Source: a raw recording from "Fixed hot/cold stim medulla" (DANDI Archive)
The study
The authors image live larval zebrafish while the water flowing past them is warmed and cooled, and ask how neurons of the medulla represent hot and cold.

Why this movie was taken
It is one of many recordings. Planes were recorded one after another, each during its own run of the same roughly 18 min temperature sequence; nobody chose this one for what it shows. Fish 89, 7 days post fertilisation, nac -/-; Elavl3-H2B:GCaMP6s; plane index 4, aimed at the medulla, though neighbouring regions may be included. One grey panel: each small spot is a neuronal nucleus, brighter when its neuron is active. 171 frames, 0-1068 s, each a 6.3 s average of 15 raw frames, so faster changes are blurred. Pixels 0.893 µm; light smoothing, fixed contrast, gamma 0.75; no motion or bleaching correction. Focus may drift; speckle is photon noise; the view may be rotated or mirrored. Water temperature (approximate): 24.7 °C at start; 18.1 at 75 s; 25.6 at 102; 24.0 at 134; 31.1 at 160; 28.6 at 193; 34.3 at 222; about 32.4 at 251-318; 18 at 410-497; 25 at 537-624; about 32.5 at 659-731; 25.3 at 805; 24.2 at 865; 17.9 at 919-969; 30 at 1004-1017; 25.2 at 1049; 31.5 at 1068.

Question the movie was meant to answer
Does the fluorescence of nuclei in this plane change with water temperature or its direction of change, and if so, which nuclei, where and when?

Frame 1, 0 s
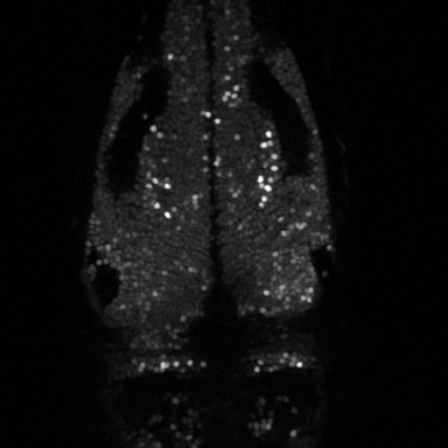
The medulla turns information about water temperature into swimming decisions. In larval zebrafish, other work shows that trigeminal and other somatosensory neurons sense heat and cold at the skin and send axons into the hindbrain. Neurons there can follow temperature itself, respond to its rise or fall, or adapt, and they feed premotor circuits that drive swims and turns. Warming and cooling the flow past this fish will test which of these responses occur in this plane, although swimming and arousal could also move the signal.

H2B-GCaMP6s reports calcium inside each nucleus, slowly and with a lag, so synaptic neuropil and fibre tracts stay dark, as in the two long nuclei-poor zones flanking the medulla. The tissue is paired about the midline. It probably narrows toward the spinal cord and widens toward the ventricle and the cerebellar or midbrain tissue, where another band of nuclei crosses the brain.

At 24.7 °C, close to normal rearing warmth, most neurons are dim. A sparse minority is bright, mainly paired lateral groups beside the neuropil, a few midline cells and the rostral band. These could be tonically active neurons, or cells with high resting calcium or strong reporter expression. One frame cannot separate these, so this is only a baseline.

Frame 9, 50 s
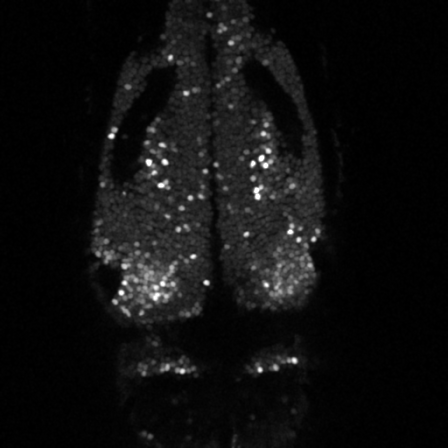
Neurons in the paired rostrolateral lobes, where the hindbrain borders the ventricle, are being recruited while the water cools. From about 25 s, dozens of their nuclei brighten progressively through 44 and 50 s, more strongly on one side. Lateral groups beside the neuropil hold nearly steady until 44 s, then brighten by roughly a fifth by 50 s, so cooling probably reaches them too, later and more weakly. Most of the medulla stays dim, so this is not a general brightness change. A few isolated neurons elsewhere, including one near the midline, also brighten.

The gradual build-up could reflect neurons signalling cold or falling temperature, with the slow nuclear reporter summing their calcium. Swimming or arousal could drive the same cells, and only later coolings can separate these. The lobes may include cerebellar granule cells, which are densely packed and receive sensory and motor input. The asymmetry may be lateralised activity or a tilted plane.

The 0 s view cannot serve as a cell-by-cell baseline: a focus shift exchanged many nuclei before about 19 s, so 19–25 s is the better reference.

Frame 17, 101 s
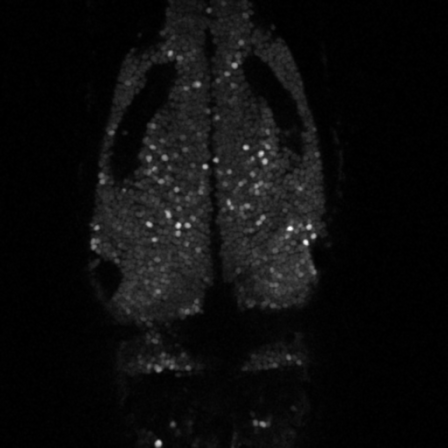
Cooling recruits a wider hindbrain population as the water nears its 18 °C minimum. The rostrolateral lobes keep brightening and the weaker side partly catches up, while scattered medial neurons on both sides of the midline join between 57 and 82 s. The lateral groups beside the neuropil strengthen further, to well above their level at 25 s, so part of their activity follows cooling. A few neurons near the spinal cord also brighten on both sides by 75-82 s.

Once the water rewarms, the lobes, lateral groups and rostral band have all dimmed sharply by 94 s and fade further by 101 s. Many of these neurons probably signal cold or cooling, with the slow reporter holding their signal just past the minimum at 75 s. A medial pair and some cells near one lateral edge stay relatively bright.

However, nuclei and tissue outlines also change between 82 and 94 s, so a focus shift, perhaps driven by rewarming, replaced some cells. The drop therefore cannot be read cell by cell as neurons switching off, whereas the build-up in the same nuclei from 50 to 75 s is firmer evidence. Arousal or swimming remains possible.

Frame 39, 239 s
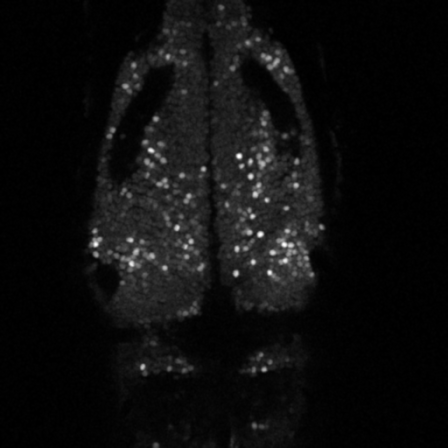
Strong warming recruits a dense bilateral band of hindbrain neurons along the caudal border of the rostrolateral lobes. Few nuclei there are bright at 144 s, a modest number appear at 170 s, after the 31 °C peak, and many more by 214 s as the water nears 34 °C. The band is still strong at 239 s, when lateral groups beside the neuropil and scattered medial neurons have also brightened. This fits heat or warming signals, although arousal or swimming at noxious temperatures could contribute.

Before this, both lobes glow faintly by 132-138 s, near the end of the slight fall from 25.6 to 24 °C, then dim as warming begins. They may therefore respond to falling temperature even above the cool range. Their cooling-related cells and the heat band could be separate populations, or some cells could respond to any thermal change.

Neurons in the caudal strips outside the neuropil are bright at 195 and 239 s but mostly dim at 170 and 214 s, perhaps responding as temperature falls from each hot peak, or with a delay to heat. However, the focal plane at 126 and 195 s differs from that at 170 and 214 s, so on-off sequences across those times are insecure; the 214–239 s increase, in similar planes, is firmer.

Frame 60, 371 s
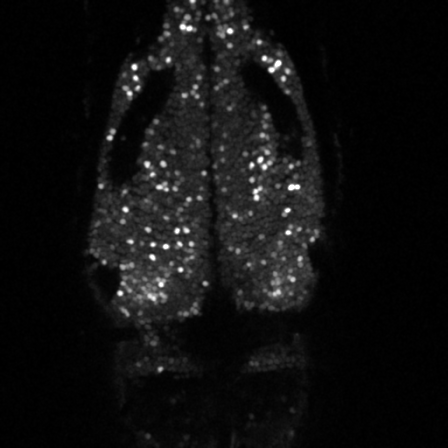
Hindbrain neurons separate transient and slowly building responses to heat from a later response to cooling. On one side the dense band along the caudal border of the lobes fades markedly by 264 s and is mostly dim by 302-327 s, although the water stays near 32 °C, which suggests signalling of warming or the 34 °C peak, or adaptation. On the other side a sparser row of band neurons stays active through the plateau. Lateral groups beside the neuropil also persist.

Neurons in both caudal strips do the opposite: they brighten steadily through the plateau and are strongest by about 350-370 s. A slow or sustained heat signal therefore fits them better than a response to falling from a hot peak.

As cooling begins after about 318 s, neurons near the spinal cord brighten clearly by 352 s. By 371 s, dense groups in both rostrolateral lobes follow, more strongly on one side, while some medial neurons active on the hot plateau dim. The plane drifts slowly throughout this cooling, so single-cell losses are insecure, but the recruitment is broad and bilateral.

The lobe cells lie rostral to the heat band, so the two populations look largely adjacent rather than intermixed. They brighten near 24-27 °C, around the temperature at which the lobes were quiet at the start, favouring falling temperature over absolute cold, though swimming could contribute.

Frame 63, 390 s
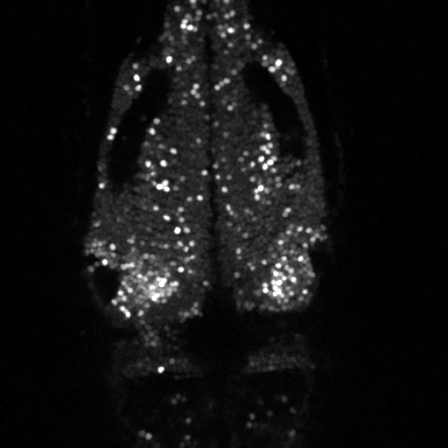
The rostrolateral lobes are in the fast-building phase of their cooling response, as the water falls from roughly 24 to 21 °C. In both lobes more neurons join and already active ones brighten at each step from 371 to 390 s. The initially weaker side gains sharply and nearly matches its partner, so the earlier asymmetry was partly a delay. Recruitment also reaches the lateral margins beside the lobes. This repeats the first cooling and strengthens a thermal explanation, but continued cooling and growing cold are now confounded, and the slow reporter may still be summing calcium; the 18 °C hold should help.

Other neurons diverge: several medial cells just caudal to one lobe dim, while a cell near the midline switches on by 377 s and stays active. Some caudal-strip neurons outside the neuropil also dim despite continued cooling, which argues against a simple sustained cooling signal there. Slight focus drift leaves such single-cell changes less secure than the steady bilateral lobe build-up.

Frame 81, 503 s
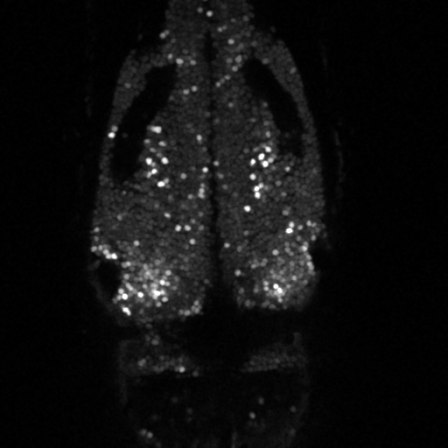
The rostrolateral lobe neurons respond most strongly as cooling ends, then adapt while the water stays cold. Both lobes peak around 408-427 s, as the water reaches 18 °C. They then fade gradually from 446 to 503 s, at a similar rate on both sides. Falling temperature therefore probably drives much of the response, with adaptation shaping the slow decline over about 90 s. However, a core of cells in each lobe stays active at 503 s, so some may signal cold itself; rewarming has barely begun.

The caudal strips, which were built up by heat, lose most of their activity while the water is still cooling and are near baseline by 446 s. Neurons near the spinal cord instead stay bright to about 408 s and fade later, through 427-471 s. The focal plane shifts between 427 and 446 s, so the exact course there is insecure; the later lobe fading, in similar planes, is firmer.

Lateral groups beside the neuropil strengthen further as the water cools, then ease only slightly through the cold hold. They were also active on the hot plateau, so they combine persistent activity or high baseline fluorescence with a cooling- or cold-related component.

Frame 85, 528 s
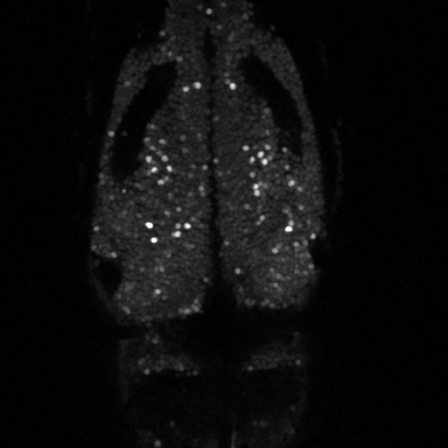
Rewarming switches off the sustained cold response in the rostrolateral lobes. The core cells still active at 503 s dim step by step, and both lobes are near background by 528 s, with the water still only about 23 °C. After the slow fade during the cold hold, this faster loss suggests that ongoing cold drive, not just reporter decay, had kept the core active; warming may also inhibit it. Neurons along the lobes' medial rim stay visible throughout, which argues against focus loss as the whole cause. The lateral groups beside the neuropil dim too, as expected if part of their activity was cold-related.

At 515 s alone, neurons in both caudal strips and along the lateral margins flash together and have subsided by 521 s. The planes on either side match well, so this is probably a brief swim or arousal event early in the warming.

A sparse medial set gains as the lobes fall. Just caudal to one lobe, one neuron of a pair strengthens by 515 s while its partner dims, two more lateral neurons appear by 521 s and brighten by 528 s, and neurons on both sides near the spinal cord brighten too. These probably signal rising temperature, since the water is still cool, though swimming or focus drift with warming could contribute.

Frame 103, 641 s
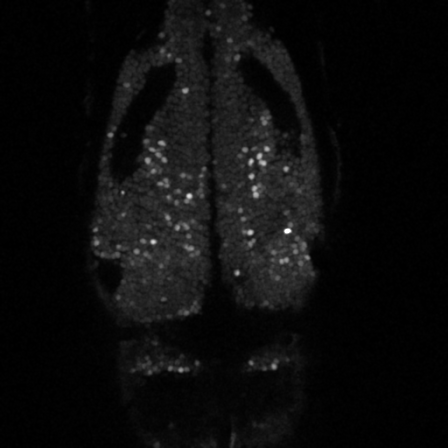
The medial neurons that appeared during the previous rewarming fall quiet once warming stops and do not return when it resumes. During the 25 °C hold, most of the bright medial cells just caudal to the lobes are gone by 547 s. The focal plane shifts then, so that loss is insecure. By 641 s, however, in a plane closer to that of 528 s and with the water warming again, the same positions are mostly dim. One of these cells was bright again by 622 s at steady temperature and weakens as warming begins. They may respond only to warming in the cool range, or their earlier appearance was partly focal.

Neurons along the lobes' caudal border and part of the rostral band brighten modestly by 641 s. This resembles a weak heat band, but on one side it began by about 616-622 s, before the water warmed, so warming is only part of the explanation.

One lobe's lateral cells brighten from 603 to 622 s at steady temperature, then partly dim, with only a faint change in the other lobe. Swimming, arousal or spontaneous activity probably drives this mainly one-sided event, so lobe activity is not purely thermal. Lateral groups beside the neuropil stay active throughout the hold and weaken slightly as warming resumes.

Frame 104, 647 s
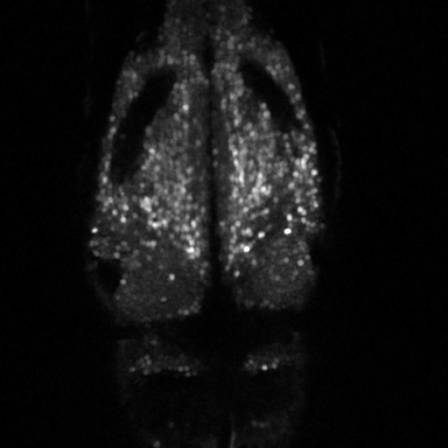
Hundreds of medullary neurons on both sides become active almost together as the water warms through roughly 30 °C. Within one 6.3 s step, dense longitudinal columns light up between the spinal cord and the lobes' caudal border, along with the caudal strips and the lateral margins. Most nuclei within the rostrolateral lobes stay dim, the rostral band does not strengthen and a strip beside the midline remains quiet, so this is a selective recruitment, not a general brightening.

Such abrupt, widespread activity differs from the gradual thermal responses seen earlier. Warming probably triggered vigorous swimming or a struggle, engaging premotor and arousal circuits, though a heat threshold could also be involved. Several cells bright at 641 s are no longer distinct, and some nuclei look smeared, which suggests movement or a small focus shift; the unchanged tissue outlines argue against that as the whole cause.

The caudal strips had built up slowly on the earlier hot plateau and flashed briefly at 515 s, so they seem to carry both heat-related and movement- or arousal-related activity.

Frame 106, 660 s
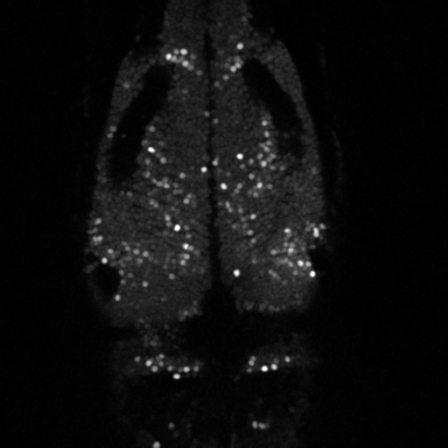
The medulla-wide burst ends almost as abruptly as it began. The dense columns and caudal strips lit at 647 s are much dimmer by 653 s and largely quiet by 660 s, although the water is still hot, about 32.5 °C. A sustained heat signal would have persisted, so a brief swim or struggle triggered by warming probably drove the burst, with an adapting heat response as an alternative.

Tissue outlines and many nuclei change between 653 and 660 s, so a focus shift exaggerates the loss cell by cell. However, the burst was dense and continuous enough that a small shift would probably have found active neighbours; instead, almost the whole medulla is at background.

What remains at 660 s is sparse and bilateral: clusters near the spinal cord, neurons beside the neuropil, the lateral lobe margins, more strongly on one side, and a brighter rostral band. These could be heat-responsive or tonic cells, but the new plane leaves their onset uncertain.

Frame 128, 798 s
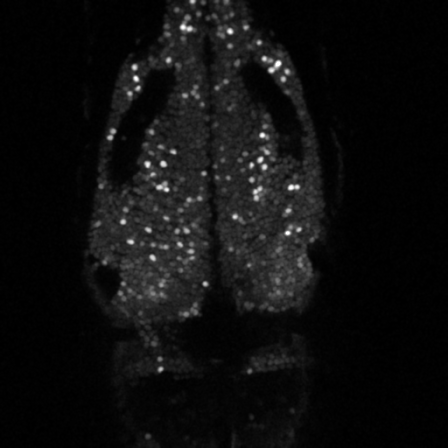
Cooling again engages neurons near the spinal cord first, while the rostrolateral lobes are only starting to respond. The spinal-end neurons are sparse on the hot plateau, brighten as the water leaves 32 °C, and form a strong bilateral group by 798 s, near 26 °C. By then many lobe nuclei on both sides have begun to glow faintly. This repeats the order of the previous cooling from heat, at temperatures still above the starting 24.7 °C, which favours falling temperature over cold itself.

Beforehand, a cluster at the caudolateral edge of one lobe stays bright through 704 s and fades as cooling proceeds, so it probably carries a one-sided heat-related signal. The rostral band fades by 729 s while the water is still hot, through adaptation or slow focus drift.

Caudal-strip neurons repeat their earlier course: they appear by 685 s, build through the hot plateau and are strongest around 760-790 s, after cooling has begun. This second slow build-up supports a delayed or sustained heat signal. Groups beside the neuropil strengthen from 729 s, suggesting a cooling-related component on top of persistent activity, though drift may contribute.

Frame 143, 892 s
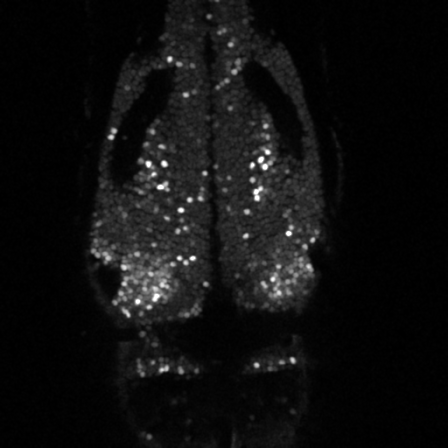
Two cooling-related populations separate here. As the fall from heat slows near 25-24 °C, neurons at the spinal end, in the caudal strips and in part of the medial medulla fade from 817 s and are mostly quiet by 861 s. The rostrolateral lobes instead strengthen modestly to 817-829 s, level off, then surge on both sides by 880-892 s as cooling resumes toward about 21 °C. This favours a lobe response to falling temperature that is strongest in the cool range, although cold itself may add to it.

The strip neurons have not returned with this second fall, as expected if heat had recruited them. The spinal-end neurons have only begun to stir by 892 s. Because some of them also brightened late in the first cooling, from 24.7 °C, they are not tied to cooling from heat; they may prefer a fast or long fall. Slow focus drift may exaggerate their loss. A different sparse medial set, including a pair just caudal to one lobe, switches on by 880 s.

The rostral band also brightens on both sides, so it is not selective for warming. Groups beside the neuropil dip, then strengthen in step with the renewed cooling, again suggesting thermal modulation of persistent activity.

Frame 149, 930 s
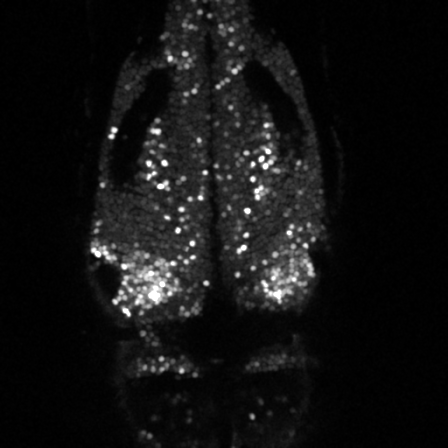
The rostrolateral lobe neurons build toward the peak of their cooling response as the water falls to about 18 °C. In both lobes active nuclei brighten and more join through 924-930 s, just after the 919 s arrival at the cold hold. This third strong cooling response fits a signal of falling temperature summed by the slow reporter, with cold itself perhaps adding to it; the hold should separate these.

Neurons near the spinal cord also return from about 898 s and form a bilateral group by 917-930 s. Here, as late in the first cooling, they follow the lobes rather than precede them, so they may include a second, cold-driven set. The caudal strips stay mostly dim, separating them from this group.

Medial neurons diverge just caudal to the lobes: a pair on one side strengthens from 905 to 924 s, while opposite it a trio dims after 917 s as a neighbour brightens. These could be different thermal tunings, but individual bright cells also vanish from the rostral band, so slight focus drift may contribute.

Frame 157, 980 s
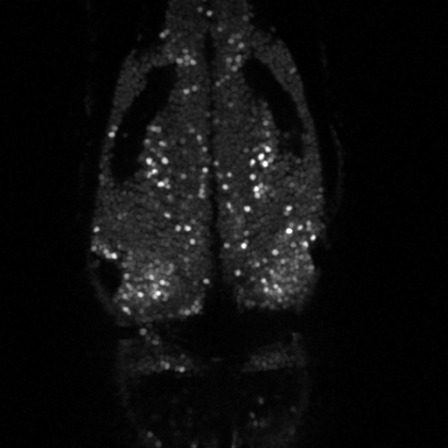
The rostrolateral lobe neurons adapt during the cold hold, then lose activity faster as rewarming begins. Both lobes are strongest around 930-936 s and fade from 949 to 961 s at a steady 18 °C, while a core of cells stays active. By 980 s, with the water still only about 20-22 °C, both lobes have dimmed sharply. This repeats the earlier cold hold, supporting a response to falling temperature plus a smaller sustained cold signal that warming removes.

Neurons at the spinal end also fade during the hold, so they look more adapting than purely cold-driven, although slow drift may add to the loss.

Individual medial neurons differ. Just caudal to one lobe, a neighbour of an active cell switches on by 949 s, mid-hold, then both dim by 980 s, so absolute temperature, spontaneous activity or swimming could drive it. Opposite, a few medial and lateral cells become brighter by 974-980 s, possibly early warming responders, although one near the midline began by 961 s.

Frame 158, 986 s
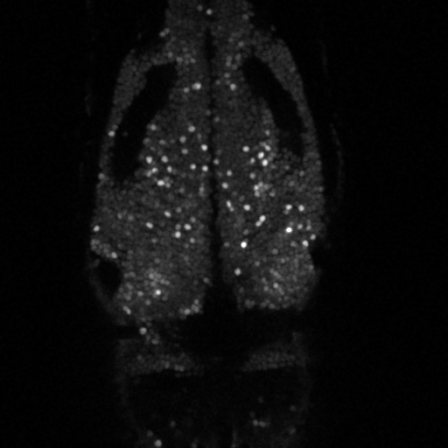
Rewarming replaces cold-related activity with a sparse set of putative warming responders. The water is only about 22-25 °C, near or below the starting temperature, so the new activity fits rising temperature better than heat. Between the lobes and the spinal end, medial neurons appear in both halves of the medulla: an adjacent pair on one side, and several scattered cells opposite. A neuron on each side of the midline also brightens nearer the spinal cord. At least two of the scattered cells occupy the same positions as cells lit at 101 and 528 s, so the same neurons have now appeared in all three rewarmings from 18 °C. That recurrence makes chance swimming unlikely. However, the plane has also returned to nearly the same depth each time, so rewarming may be bringing already active cells into view.

The rostrolateral lobes lose most of their remaining core, and the spinal-end clusters dim too, consistent with lost cold drive or active inhibition by warming. Many neighbouring medial cells stay active in place, so the exchange is selective. Some losses look fast for a slow nuclear reporter, and bright rostral-band cells also vanish, as a slight focus shift would produce.

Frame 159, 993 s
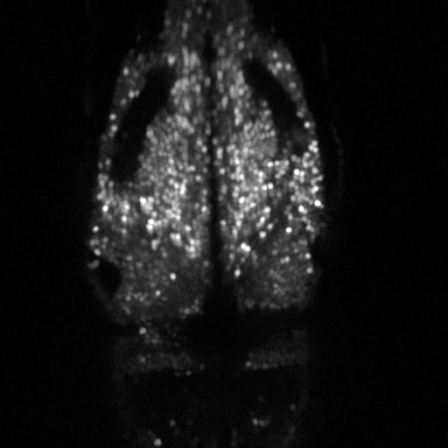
A second medulla-wide burst recruits hundreds of neurons on both sides within one 6.3 s step, as the water warms through roughly 26 °C. Dense columns light up from the spinal end to the lobes' caudal border, with the lateral margins and caudal strips. The rostrolateral lobes stay mostly dim, the rostral band does not strengthen and strips beside the midline remain quieter, repeating the 647 s pattern.

The earlier burst came near 30 °C, after a 25 °C hold. This one starts cooler, during faster warming from 18 °C, so a fixed heat threshold now looks unlikely. Rapid warming more probably triggers a vigorous swim or struggle, engaging premotor and arousal circuits. Nuclei toward the spinal end look stretched along the body axis, which suggests movement, though tail motion was not recorded here. A few cells bright at 986 s persist, but smearing or a focus shift makes most others hard to match. The sparse warming responders can no longer be separated from this burst.

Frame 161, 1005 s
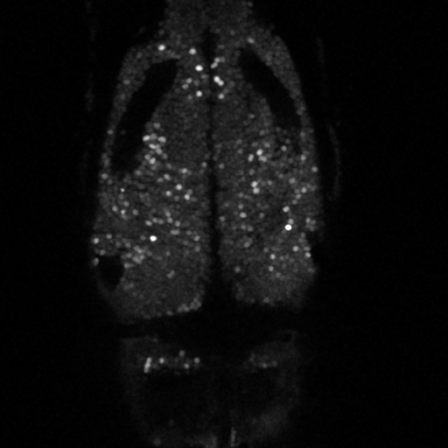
The medulla-wide burst outlasts the movement that probably came with it, then appears to collapse. At 999 s nuclei are round again, no longer stretched as at 993 s, which suggests the fish has stopped moving. Yet the columns, caudal strips and lateral margins stay active, dimming mainly toward the spinal end, as expected of a slow reporter after a swim or struggle. A one-sided group in the rostral band also switches on by 999 s and persists at 1005 s, possibly a later response to warming or the movement.

By 1005 s almost all burst neurons are gone, although the water is near 30 °C. More than half of the burst signal had survived the step before, so a complete loss in the next step is too fast for reporter decay alone. Nuclei and outlines change as well, so the plane has shifted. In other recordings from this fish, planes above and below light up at this same rewarming and also fall to baseline within about two steps. The burst is therefore probably thick rather than confined to one layer, and truly brief.

The new plane shows bilateral clusters near the spinal cord, groups beside the neuropil and scattered medial neurons, much as at 660 s. These may be heat-responsive or tonic; their onset is hidden.

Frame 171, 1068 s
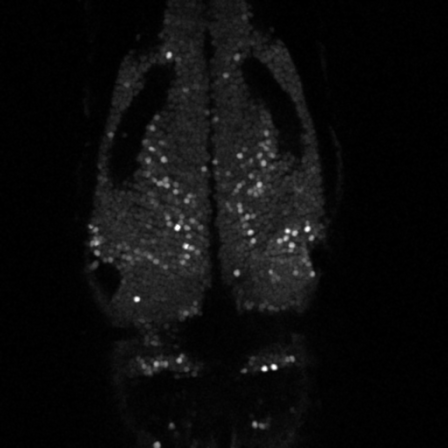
The rostrolateral lobes answer one last cooling weakly, and mainly on one side. As the water falls from 30 to about 25 °C, many nuclei in one lobe begin to glow faintly by 1037 s, are strongest around 1043-1049 s and are fading by 1055 s. The opposite lobe changes little overall; it already held bright neurons at its edge at 1018-1024 s, which may be heat-related, movement-related or spontaneous, and only a faint glow joins them. The planes at 1018 and 1055 s look alike and the responding lobe is still brighter at the later time, so its response is probably real. It again favours falling temperature over cold, and its modest size fits a response strongest in the cool range.

Groups beside the neuropil strengthen during this cooling and weaken again by 1068 s, repeating their earlier rises as water cools. Some medial cells just caudal to the lobes persist. The spinal-end clusters are mostly gone by 1018 s, still near 30 °C, though a focus shift may contribute.

At 1068 s, after rapid warming to 31.5 °C, the lobes are dim and the rostral band is bright, but the plane has changed again, so neither is secure. No medulla-wide burst is visible, suggesting that rapid warming does not reliably trigger one, unless the shift hides it.

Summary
Other work shows that skin thermosensory neurons relay temperature to the hindbrain, which feeds swimming circuits. Here, different hindbrain populations responded to cooling and warming. The paired rostrolateral lobes, possibly cerebellar, built up during cooling (25-75, 371-427 and 880-936 s). They partly adapted at 18 °C, then dimmed sharply on rewarming (503-528, 961-986 s). Neurons near the spinal cord brightened earlier during cooling from heat (352, 798 s), but followed the lobes in the coolings from about 24-25 °C (75, 917-930 s).

Strong warming recruited a band along the lobes' caudal border (214-239 s), which faded by 302-327 s on one side but partly persisted on the other. Caudal-strip neurons built up slowly on both hot plateaus (239-352, 685-785 s). Sparse medial neurons, some of them the same cells, appeared in early rewarming (101, 528, 986 s). Two medulla-wide bursts (647, 993 s), and a small flash in the strips and lateral margins (515 s), probably accompanied swimming or a struggle. Groups beside the neuropil were persistently active, but strengthened clearly in each strong cooling and weakened on rewarming.

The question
Partly answered. Nuclear signal changed with temperature, and direction mattered. The lobes give the clearest answer: three strong bilateral cooling responses, supported by 50, 390 and 930 s, with decline during the cold holds and loss on rewarming (528, 986 s). Their smaller responses during cooling above about 24 °C (132-138, 798 and, mainly one-sided, 1043 s) favour falling temperature, strongest in the cool range, while the core active at 503 s suggests an added cold signal. Heat-related build-up in the caudal strips repeated on both plateaus. Responses at the lobes' caudal border (239 s) and in medial neurons (528, 986 s) are less secure, because the focal plane moved with water temperature and returned to similar depths at similar phases. Cells were not tracked throughout and swimming was not recorded, so individual tuning remains unresolved.

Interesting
1. Medulla-wide bursts at 647 and 993 s largely spared the lobes. They may be premotor and arousal activity during an escape-like swim triggered by warming. Two other planes of this fish burst strongly at the same final rewarming, but one also burst near 18 s while temperature barely changed, so warming is not the only trigger. Confidence: high that the recruitment was widespread, moderate for the cause; the collapse is exaggerated by focus shifts. Test: record tail movement or motor nerves with fast volumetric imaging, including under paralysis.

2. Spinal-end neurons preceded the lobes in both coolings from heat, but followed them in both coolings from about 24-25 °C. They may signal relief from heat, with a second set responding to cold. Confidence: moderate for the order, low for two sets. Test: cool from several starting temperatures at matched rates, tracking cells in 3D.

3. The lobes were unequal: one lagged during cooling (371-390 s), and one brightened at steady temperature (603-622 s). This could reflect lateralised sensory or turning-related activity, or plane tilt. Confidence: low. Test: image both lobes volumetrically, cool each side separately and record turns.

